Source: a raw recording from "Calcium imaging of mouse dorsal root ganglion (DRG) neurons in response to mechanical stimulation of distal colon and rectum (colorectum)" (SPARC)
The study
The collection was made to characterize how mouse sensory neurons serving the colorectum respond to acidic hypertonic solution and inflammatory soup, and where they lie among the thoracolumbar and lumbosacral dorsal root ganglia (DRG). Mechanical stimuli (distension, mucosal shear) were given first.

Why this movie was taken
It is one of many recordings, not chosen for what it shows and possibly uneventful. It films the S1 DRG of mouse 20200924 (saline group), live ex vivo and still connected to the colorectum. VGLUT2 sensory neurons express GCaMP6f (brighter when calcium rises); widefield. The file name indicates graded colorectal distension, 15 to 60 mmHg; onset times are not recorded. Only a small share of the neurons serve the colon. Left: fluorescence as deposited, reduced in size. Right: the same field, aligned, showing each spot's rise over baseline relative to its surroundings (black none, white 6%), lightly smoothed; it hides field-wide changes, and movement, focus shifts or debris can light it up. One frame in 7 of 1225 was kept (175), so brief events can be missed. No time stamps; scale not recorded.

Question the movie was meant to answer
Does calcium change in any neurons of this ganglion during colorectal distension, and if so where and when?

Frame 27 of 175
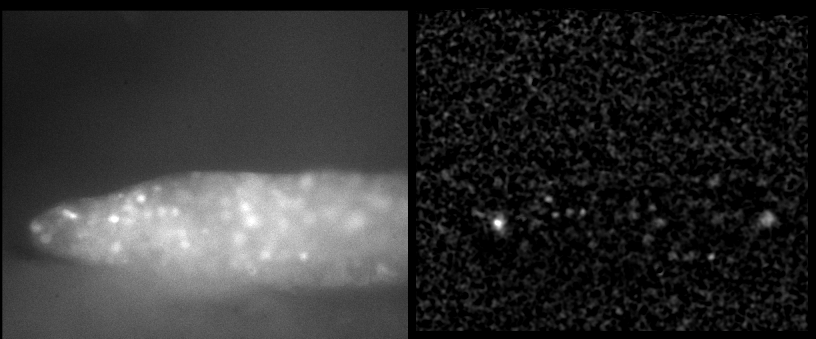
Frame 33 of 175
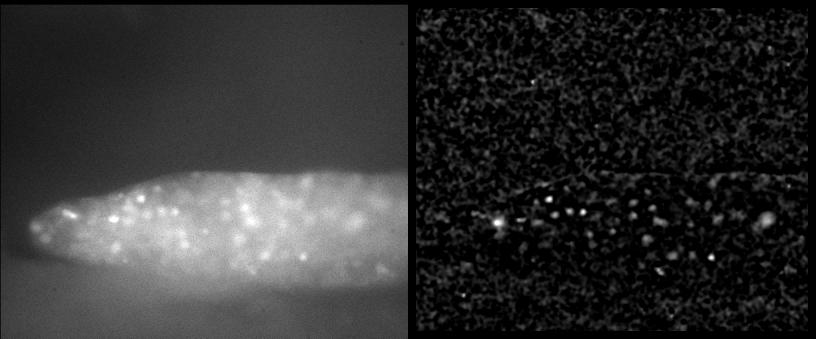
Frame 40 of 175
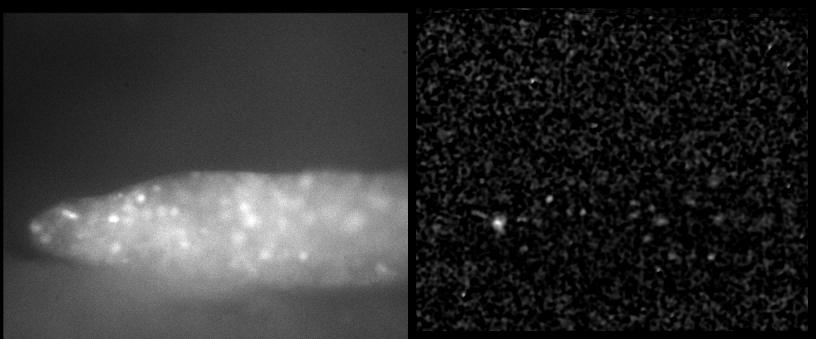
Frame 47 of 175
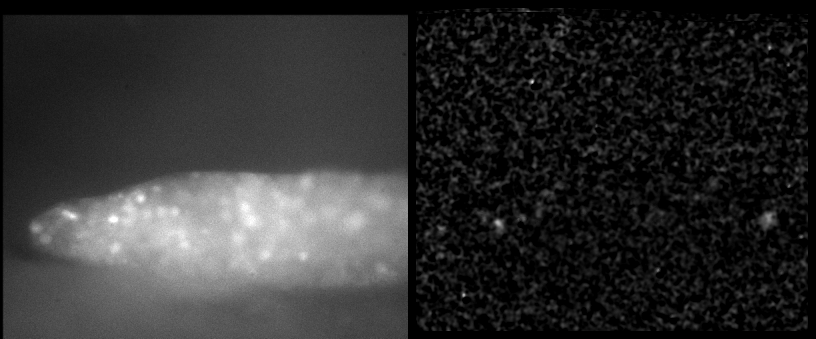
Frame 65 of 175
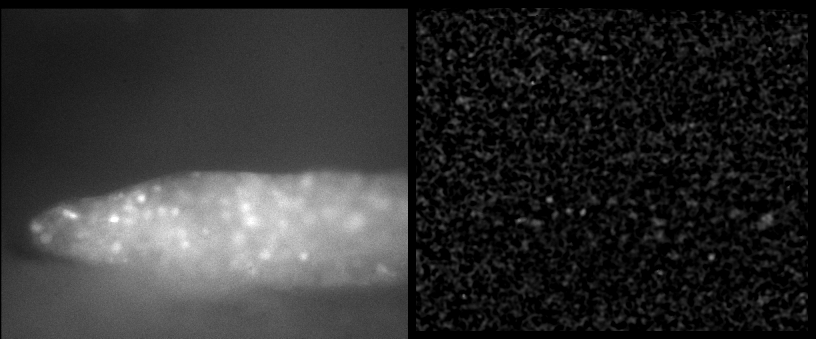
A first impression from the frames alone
A deep-looking neuron raises calcium with inferred pressure steps 1, 2 and 3 and clears it gradually after each. Seen: a filled, soft-edged signal rises within a few frames of the ganglion's first three pulls. It falls over about six frames after the first release, and gradually after the second and third, while sharp somata and the tissue margin change abruptly with movement. Known: spikes invading a DRG soma admit calcium, which clears more slowly. Inference: a low-threshold colorectal afferent that keeps firing during stretch. Its absence in step 4, when the ganglion is most displaced and defocused, cannot be read as silence. The notes report activity at the matching position in a second recording of this ganglion.

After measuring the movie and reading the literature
A sensory nerve cell that follows gut stretch
In one recording, one nerve cell in a mouse sacral ganglion raised its calcium at each of four tugs that probably mark gut inflation, weakly and briefly at the strongest, but it did so at only two of four tugs in a second recording and at none of the first three in a third.

The main limits come first. There is no sham pull, pressure record, gut tracer or electrical recording, and the response repeats only partly. This is one cell in one mouse.

In Lyr1 the finding holds. The ganglion is tugged four times in growing, evenly timed steps, probably the published 15-60 mmHg series. A dim spot beside the brightest blurred soma rises after 4 of 4 tugs. With local shift and blur fitted, the first three rises are 3.8-5.0% above the preceding baseline, matched by 0 of 186 other positions; the fourth is 1.4%, matched by 3. After 3 of 3 early releases, with the tissue nearly still, it stays bright and then fades by 1.8-3.5% (0 of 186). Tugs of 10, 14 and 21 px give equal plateaus and 33 px a smaller one. Movement alone does not explain this, although a nearby dipole shows that movement contributes to raw amplitudes. Measurements use the fluorescence panel; dropping 6 of 7 frames cannot create such long rises, but registration and overlap limit accuracy.

Three details of the first reading change. The active spot is offset 8-9 px from the bright soma. Clearing is not clearly slower after steps 2 and 3. Step 4 is not blank: a smaller rise ends before release, and the signal also sags during steps 2 and 3.

Other measurements go against a simple stretch afferent. In Lyr1 the spot fades before the first tug (0 of 186 match), suggesting earlier activity. In Lyr2, at the same tissue coordinate, it rises at 2 of 4 tugs; it brightens after the first release instead of fading, and falls clearly after only 1 of 3. In Lyr3 it fails at 3 of 3 early tugs and rises only late in step 4, while another cell there responds to step 1. The narrower Lyr2 signal suggests a cell out of focus in Lyr1; depth was not measured.

What is seen is calcium-like activity in one neuron, step-related in Lyr1. I put genuine calcium at 0.9. That it is a low-threshold colorectal afferent is an inference at 0.5; ongoing firing (0.25) and nerve traction (0.15) remain. Mechanism is untested.

The kind of response is known. PMC6513768, opened, describes low-threshold afferents with sustained GCaMP6f signals during the same distension, including in S1; PMC7991386 uses the same classes. Neither, in the parts read, shows this cell. What remains new is its early end in step 4 and its variability across three recordings, neither secure. The result is real but ordinary.

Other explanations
1. Spontaneous or ongoing firing, partly coincident with or modulated by steps (about 0.25). For: Lyr1 pre-pull decline; Lyr2 activity in the first gap; only 6 of 11 clean step tests positive over three recordings (Lyr1 4/4, Lyr2 2/4, Lyr3 0/3). Against: in Lyr1 four onsets follow four pulls by 2-4 kept frames.

2. Firing caused by traction on the ganglion or its nerve, not by gut stretch (about 0.15). For: each pull coincides with the response. Against: equal response to unequal pulls, and weaker at the largest; Lyr3 makes the same pulls without it. Not excluded: no sham movement.

3. Movement, focus or registration artefact (about 0.07). For: tissue moves and blurs at each step; dipole present; small settling movements persist. Against: falls at nearly fixed padding and within holds are matched by 0 of 186 positions with shift and blur fitted; one-signed difference maps after releases 1 and 2.

4. Calcium in the bright resting soma itself (about 0.2, only a question of which cell). Against: peak offset 8-9 px in the same direction in two recordings.

5. Glial calcium (about 0.02): VGLUT2-driven expression argues against it.

Could processing have made it? All measurements use the left fluorescence panel, not the normalised right panel. Keeping 1 frame in 7 cannot create a rise of 20 or more kept frames but hides single transients and onset latency. Registration, 8-bit values and downsizing can create dipoles and alter amplitude; they do not explain changes at fixed position. Widefield overlap can merge two cells. Fitted percentages depend on the assumed spot width.

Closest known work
Nearest, opened in part: PMC6513768. Same: laboratory, VGLUT2/GCaMP6f mice, ex vivo colorectum-to-DRG preparation, 5-s graded distension, several focal planes, LT-muscular class, S1 responders (8.3% of 791), sustained elevated fluorescence when spikes fuse. Differs: cells pooled into classes; passages read report no early end at the highest step and no within-cell variability across repeats.

PMC7991386 (opened). Same method and class rules; also pooled.

PMC3791392 (not opened): stretch-activated firing imaged in spinal afferent endings of mouse colon, per title and abstract opening; endings, not somata.

PMC6288476 (not opened): review of colorectal spinal innervation.

What is left as new: only one cell's early end in step 4 and its variability across three recordings, both unsecured.

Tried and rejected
- Plateau height from local contrast alone: motion-contaminated; replaced by nearly fixed-position tests and regression, then by 167-187 null positions and a second template.
- My earlier statement that Lyr2 simply repeats the response: narrowed to 2 of 4 pulls; step 2 fails because the signal was already high.
- 'Silent in step 4': rejected for Lyr1.
- 'Clears more slowly after steps 2 and 3': not supported.
- My earlier doubt about the pre-pull decline: 0 of 186 positions match it, so it counts as evidence for ongoing activity, though settling is not fully excluded.
- Clearing fits in Lyr2 after releases 1 and 2: failed or uncertain.
- Lyr1 and Lyr2 as simultaneous views: not supported; fine cell traces correlate at 0.10 and padding differs. Global background did correlate at 0.79, attributable to shared step timing (inference).
- Other preparations: first search split panels wrongly; redone, it found mostly edge and margin movement in L5 and S1 distension and slow drifts in the shear movie. Not usable as controls.

